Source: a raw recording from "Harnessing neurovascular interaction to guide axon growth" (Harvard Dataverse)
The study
The authors grow human brain endothelial cells (hCMEC/D3, unlabelled) with GFP-labelled human brain pericytes in collagen/hyaluronan gels inside microfluidic devices, where they form microvessels, and test vessel alignment, barrier function and axon growth. No neurons or axons are described in this assay.

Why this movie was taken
It belongs to the barrier assay, in which several stage positions per device are imaged while 4-kDa FITC-dextran is perfused through the gel, outside the vessels, with or without thrombin. This is one field of a high-hyaluronan gel read from the file name as grown without flow; no thrombin is named. Day 5 per the paper; pump rate and perfusion onset are unrecorded. Grey is 488 nm fluorescence, showing GFP (bright cells) and dextran (diffuse) in one channel; places without dye or GFP look dark. Single confocal plane, 39 frames 92.7 s apart, 0 to 58.7 min from frame 1; 0.82 µm/pixel. Contrast is fixed (gamma 0.7), images are smoothed and shrunk, and nothing is registered, so gel or focus drift can move cells or take them out of plane. Horizontal seams or abrupt view changes are artefacts. The field need not contain a lumen, and may overlap others from the device.

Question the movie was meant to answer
How does dextran fluorescence change over time in the gel and, if any are in view, inside vessel lumens?

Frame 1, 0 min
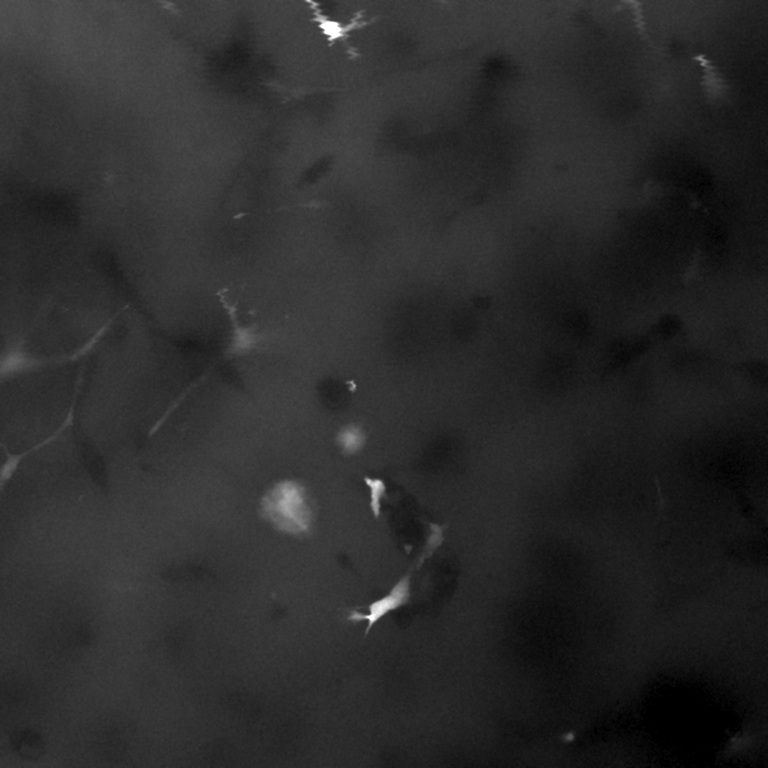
Brain endothelial cells and pericytes share a collagen/hyaluronan gel here, a reduced model of the blood–brain barrier. Endothelial cells assemble tubes and seal their borders with junctions, while pericytes lie along the outer wall and, in other work, help stabilise the vessel and tighten the barrier. The assay challenges that wall from outside: 4-kDa FITC-dextran, small enough to diffuse through the gel's pores, should enter a lumen slowly if junctions are tight and faster if they leak.

Dextran has already reached much of the gel, since a diffuse haze surrounds the cells, but it is weaker toward the right and lower right, so supply is probably still incomplete there. GFP pericytes extend long, branched processes on the left, and two rounded GFP bodies may be unspread or out-of-focus cells. The most informative structure is near the centre, where an elongated pericyte and a smaller GFP piece border a dark, irregular body about 130 µm long. Dextran is excluded from it, which fits unlabelled endothelial cells, perhaps around a closed lumen; a solid cell cluster would look equally dark, and no distinct wall is resolved. Smaller dark spindles are probably single unlabelled cells. Zigzag processes near the top reflect movement during scanning, not cell shape.

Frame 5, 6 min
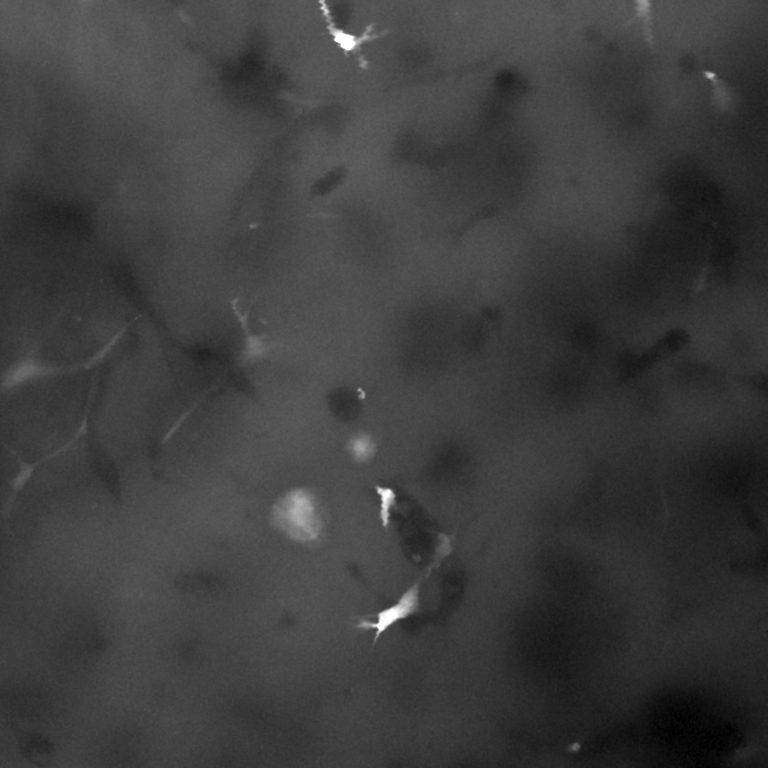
Dextran is still loading the gel. The haze between cells brightens steadily over these 6 minutes, including on the right, though the lower right remains darkest, so the field has not equilibrated. At free-diffusion rates of roughly 100 µm²/s, a 4-kDa dextran would need tens of minutes to cross a field this wide, so a gradual rise is expected; slow perfusion through the gel may add to it.

The unlabelled cells keep dextran out, and their outlines sharpen as the gel around them fills. The body beside the central pericyte stays clearly darker than the gel, so it shows no obvious filling. That fits a closed lumen or simply intact cells. A small bright spot inside it was already present at the start, so it is not evidence of a new leak; it may be a bit of pericyte or trapped dye.

Pericytes and dark cells shift together by more than 10 µm, which is gel or stage drift rather than migration.

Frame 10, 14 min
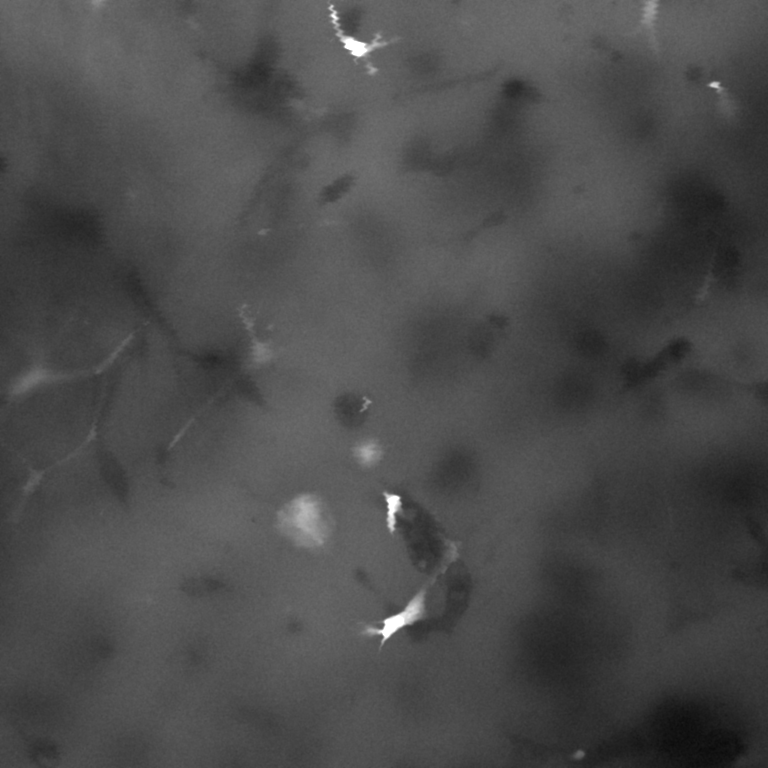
Dextran keeps accumulating in the gel: the haze near the centre brightens by about a third over these 8 minutes, allowing for display gamma. Supply therefore still exceeds what the gel has taken up. The right side is dimmer but gains proportionally more, so the left-to-right gradient is flattening, as expected if much of the dye arrives from the left. Some of the broad dim patches there are probably cells above or below the plane that displace dye, so they need not all be poorly supplied gel.

The unlabelled body beside the central pericyte stays darker than the gel, with no bright front moving inward from its edge. It does lighten, but roughly in step with the gel beside it, keeping about 60% of that gel's brightness. Out-of-plane dye would do this, whereas slow filling should raise the fraction. This does not demonstrate tight junctions: intact plasma membranes also exclude dextran, so a solid group of living cells would look the same.

The pericytes keep their shape and contacts. Fine processes on the left look fainter, probably because of slight focus drift and the brighter surrounding haze rather than retraction.

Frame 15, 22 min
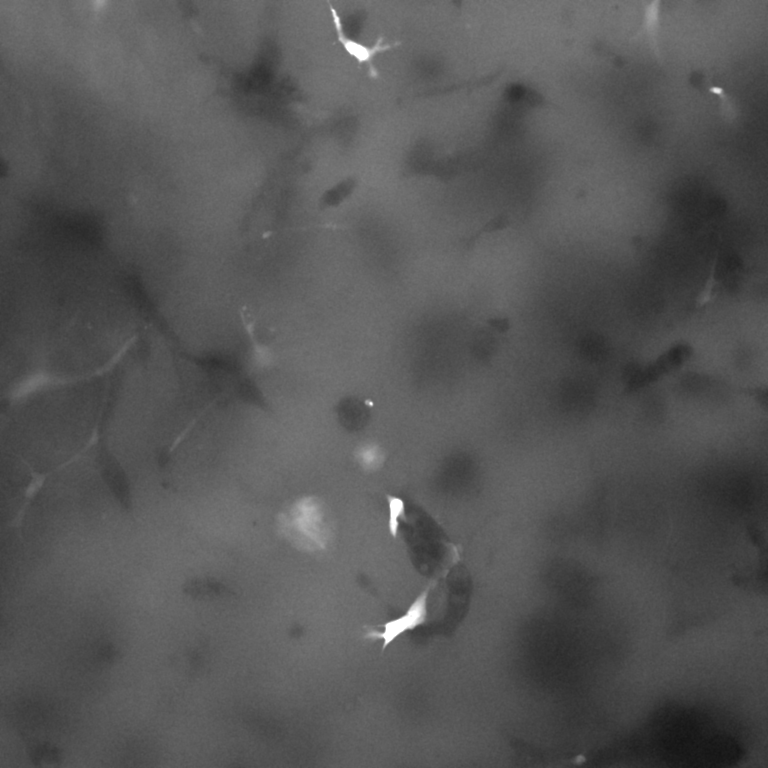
Dextran is still loading the gel with little slowing. The haze near the centre rises by about a fifth, nearly the same absolute gain as in the previous 8 minutes, and the right edge by about a quarter. The gel is therefore not yet near balance with its supply; the lower right remains darkest but is catching up.

The unlabelled body beside the central pericyte stays darker than the gel and lightens only in proportion to it, so it gives no sign of filling. With scan jitter gone after 17 min, it resolves as two dark lobes with a pericyte process running between them, and the upper lobe has a mottled interior. That texture fits cell bodies, perhaps with vesicles or small dye-excluding organelles, better than one open, evenly dark lumen, though a single plane cannot settle this. The paler area between the pericyte and the lower crescent was already present, so it is more likely gel or thin pericyte cytoplasm than a new leak.

The left-hand pericytes' fine processes lose their scan jitter but not their faintness, and a thin diagonal one dims further. Slow focus drift remains the likeliest reason. At the rim of the round unlabelled cell, a tiny GFP-positive piece changes from forks to a compact spot by about 19 min, probably local motility, although jitter distorts its earlier outlines. No whole cell visibly migrates.

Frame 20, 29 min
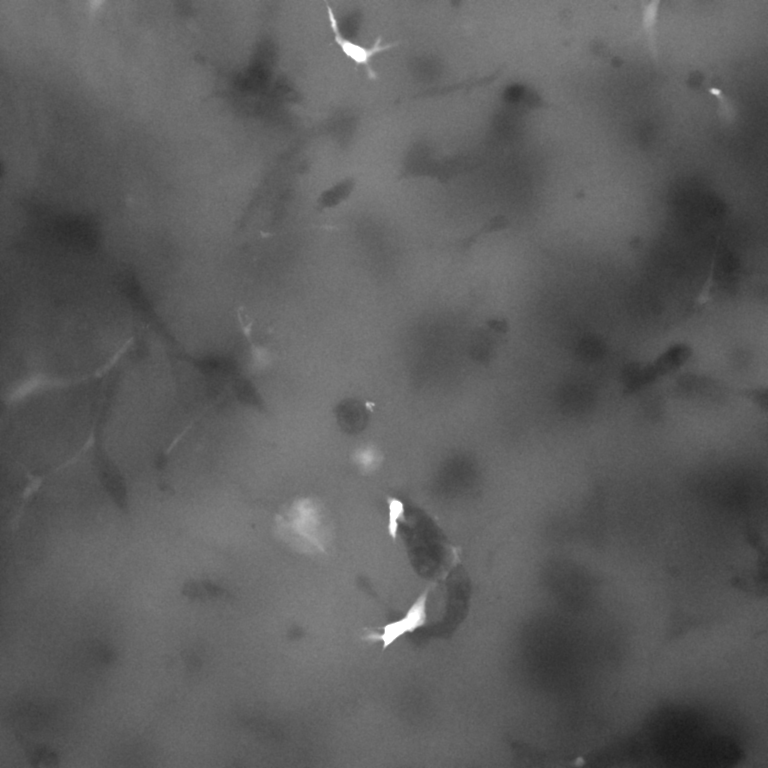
Dextran is still loading the gel at a slowing but clear pace: the haze around the cells brightens by about 15% near the centre and slightly more at the right edge over these 8 minutes. The broad dim patches on the right and the dark area at lower right keep nearly the same shape. Dye that was merely arriving late should blur such borders, so dye-excluding cells above or below the plane probably explain these cores. Slower supply also contributes, because the gel around them is still gaining on the centre.

Both lobes beside the central pericyte remain darker than the gel and lighten only in proportion to it, with no progressive filling. The upper lobe keeps its granular interior, which still favours cell bodies over an open lumen, so this structure cannot measure barrier leakage.

The tiny GFP-positive piece touching the round unlabelled cell changes from a compact spot to short forks that rearrange between frames. It may be a pericyte tip or fragment moving filopodium-like protrusions. Slight focus drift could also reveal different parts of it, although the fine processes on the left hardly change over the same minutes.

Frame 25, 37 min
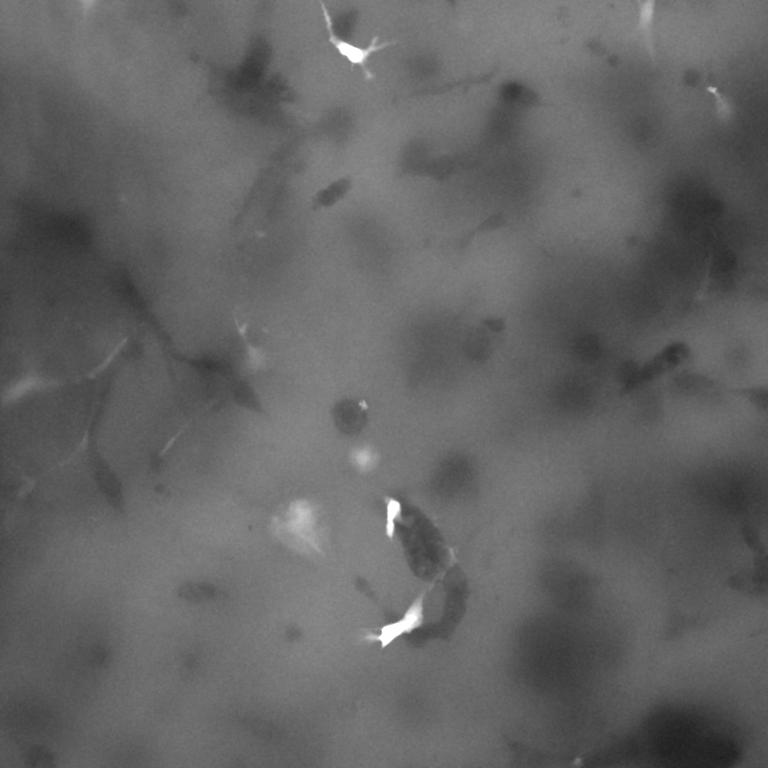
Dextran is still accumulating in the gel, but more slowly: the haze brightens by about 10% near the centre and somewhat more at the right edge over these 8 minutes. The central gel is approaching balance with its supply while the right still catches up. The broad dim patches on the right and at lower right keep their outlines, as expected if dye-excluding cells above or below the plane cause them.

Both lobes beside the central pericyte still exclude dextran, and no bright edge moves inward. The upper lobe remains granular, while the lower crescent is smoother and slightly paler. The crescent was mottled and just as dark early on, so this difference has developed gradually. Its brightness relative to the gel beside it is steady over this interval, so a cell slipping partly out of the plane explains the change better than dye entry.

The tiny GFP piece on the round unlabelled cell keeps rearranging its short forks while that cell holds its outline. This modestly favours active protrusion over a focus effect. The larger pericytes keep their shape. Some fine processes brighten as others fade, so slight focus drift, rather than coordinated growth or retraction, probably explains those changes.

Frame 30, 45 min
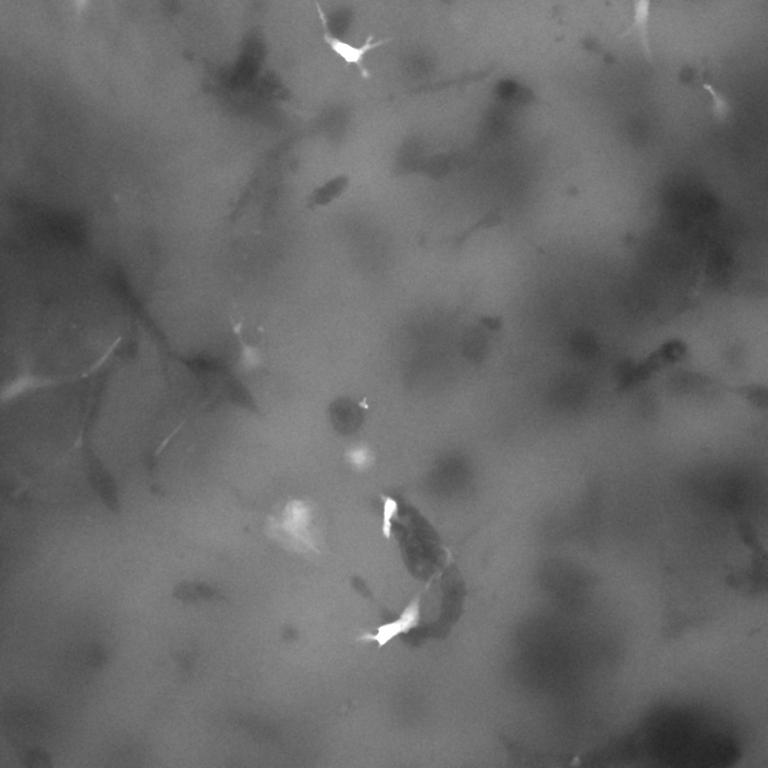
Dextran loading of the gel continues to slow but has not stopped: the haze between cells brightens by about 7% near the centre and 10% at the right edge over these 8 minutes, and the dim patches on the right keep their shape. Supply and uptake are moving toward balance, with the right side last.

Both lobes beside the central pericyte still exclude dextran, with no bright edge advancing inward. The upper lobe stays granular and keeps the same brightness relative to the gel beside it. Plasma membranes remain effective barriers here, but without a resolved lumen this says nothing firm about junctions.

The tiny GFP piece beside the round cell changes from a compact spot to forks, a hook, a spot and forks again, while shifting roughly 5 µm outward to the cell's rim. Because the cell and its neighbours drift together the other way, this is probably real local motility, perhaps a protruding pericyte tip or a motile fragment. Larger pericytes hold their shape. On the left, the lower pericyte's branch fades while an upper process sharpens, so the focal plane is shifting through them rather than the cells retracting.

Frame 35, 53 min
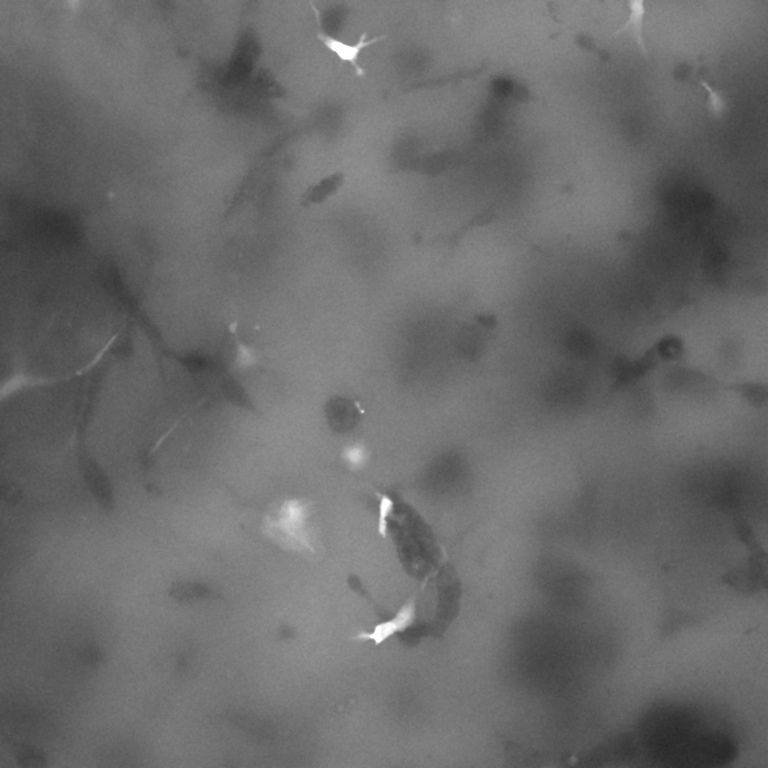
Dextran in the gel reaches a near-steady level. The haze between cells brightens by only about 4%, almost all of it before 49 min, and the dim patches on the right persist. This suggests that supply and uptake nearly balance, although unequal supply could still hold some areas lower.

Both lobes beside the central pericyte still exclude dextran. The upper lobe's granules persist and its brightness relative to the gel hardly changes. With no resolved lumen, the persistent darkness shows that the cells keep dextran out but gives no measure of junction permeability. On the right, a pale spot 4–5 µm wide becomes nearly enclosed by the dark, rounded end of an elongated unlabelled cell. It could be a vacuole, a tiny lumen or a different optical slice through the cell.

The tiny GFP piece changes from forks to a short streak ending in a bright spot and slides a few micrometres along the round cell's rim. That cell drifts with its neighbours, so the piece probably moves locally, as a pericyte tip or motile fragment might. Larger pericytes keep their positions relative to neighbours. The lower-left pericyte has almost vanished, cell body included, while a process above it sharpens; a changing focal plane explains this better than retraction.

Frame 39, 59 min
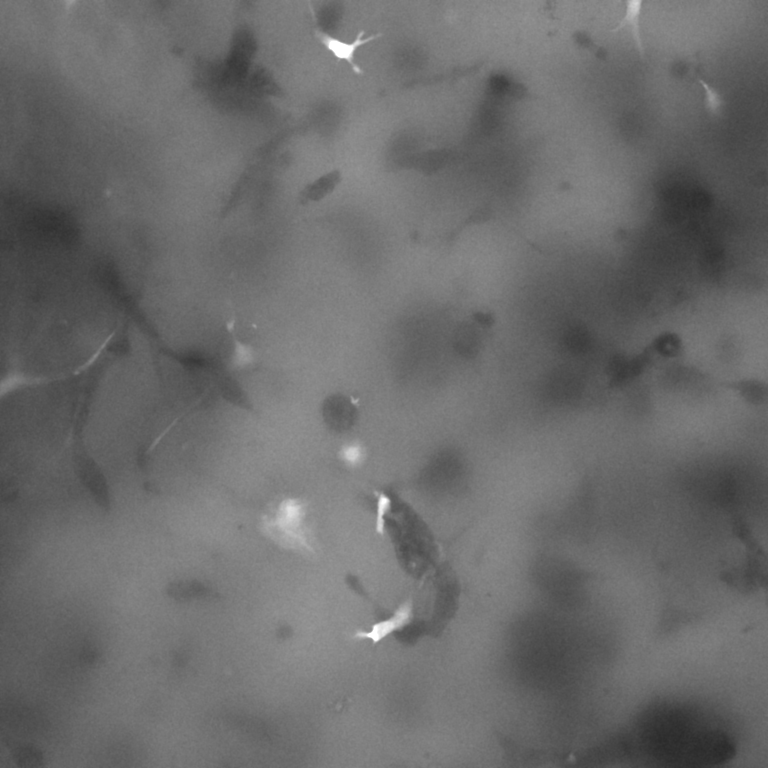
Dextran in the gel has stayed close to steady: the haze between cells shows no clear rise over these 6 minutes, and the dim patches on the right keep their outlines.

Both lobes beside the central pericyte still exclude dextran after almost an hour. The paler area next to the lower crescent becomes less distinct rather than brighter, and the pericyte process between the lobes softens, which fits slight focus drift and not a leak. On the right, the rounded end of the elongated unlabelled cell now closes into a complete dark ring around its pale spot. The spot stays well below the brightness of the gel beside it, at roughly 60%, with no clear rise. It could be a vacuole or a tiny lumen, but a shift in focal plane explains it as well, so it is not evidence of dye entry.

The tiny GFP piece goes from a streak to two spots, then short forks, and moves about 6 µm along the round cell's rim, relative to that cell. It is probably a motile pericyte tip or fragment.

Overall, this field records gel loading, but without a resolved lumen it cannot measure vessel permeability.

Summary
Brain endothelial cells and pericytes normally build a barrier together: endothelial junctions seal the tube, and pericytes brace its outer wall. Here 4-kDa dextran challenges that wall from the gel side. Dextran was already present at 0 min. Allowing for display gamma, the central haze roughly doubled by 14 min, tripled by 29 min and then slowed to a near-plateau from about 49 min. The right side started dimmest and caught up proportionally faster. An overlapping field of the same culture shows brighter, dye-rich gel and a gel edge to the left, so dye probably spreads from there, by diffusion, perfusion or both. Broad dim patches on the right persisted, probably because cells above or below the plane displace dye, with later supply adding to the contrast early on.

Unlabelled cells, including the two lobes beside the central pericyte, stayed darker than the gel throughout. The lobes lightened almost in step with the gel beside them: the upper lobe held about 60% of its brightness, and the crescent rose slightly to 64%. Out-of-focus dye probably explains most of this, although a little uptake is not excluded. The upper lobe's granular interior favours cell bodies over an open lumen. Large pericytes kept their positions relative to neighbours, while a tiny GFP piece kept changing shape.

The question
The movie answers the question partly. For the gel, the answer is fairly clear: fluorescence rises at every interval, by about 60% in the first 6 min, a third to 14 min, a fifth to 22 min, 15% to 29 min, 10% to 37 min, 7% to 45 min and 4% to 53 min, then is level to 59 min. These are relative brightness values near the centre. Unknown detector offset and unrecorded perfusion onset prevent a concentration or transport rate from being read.

For lumens, it gives no answer. No lumen is resolved, and the best candidate, beside the central pericyte, looks like cells from 22 min onward. Its persistent contrast with the gel shows that cells displace or exclude dextran, but it does not measure junction permeability. Nor does this single field reveal any thrombin effect.

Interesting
First, the tiny GFP piece on the round unlabelled cell alternates between spots, forks and streaks, and shifts back and forth by several micrometres along that cell's rim without leaving it. It could be a pericyte tip probing a neighbour, or a motile fragment. I am moderately confident the motion is real, because the host cell keeps its outline and the changes continue after scan jitter ends. Fast z-stacks with membrane and actin labels would show whether it connects to a pericyte.

Second, the rounded end of an elongated unlabelled cell on the right shows a pale spot inside a dark rim: a notch by about 37 min, nearly enclosed by 53 min and a full ring by 56 min. The spot stays at roughly 60% of the neighbouring gel's brightness from 53 to 59 min. It could be a vacuole, an early lumen or merely a new optical section; confidence is low, because a pericyte on the left leaves the plane over the same period. Z-stacks with an endothelial membrane marker and a second, later tracer would separate these.

Third, the larger GFP body looks rounded at 0 min but more irregular, with ray-like extensions, later. Spreading is unlikely: its length stays near 55 µm, its apparent area shrinks rather than grows, and the overlapping field already shows it wedge-shaped at the start. Focus drift and the brightening haze are the likelier cause. Drift-corrected volume imaging would test this.

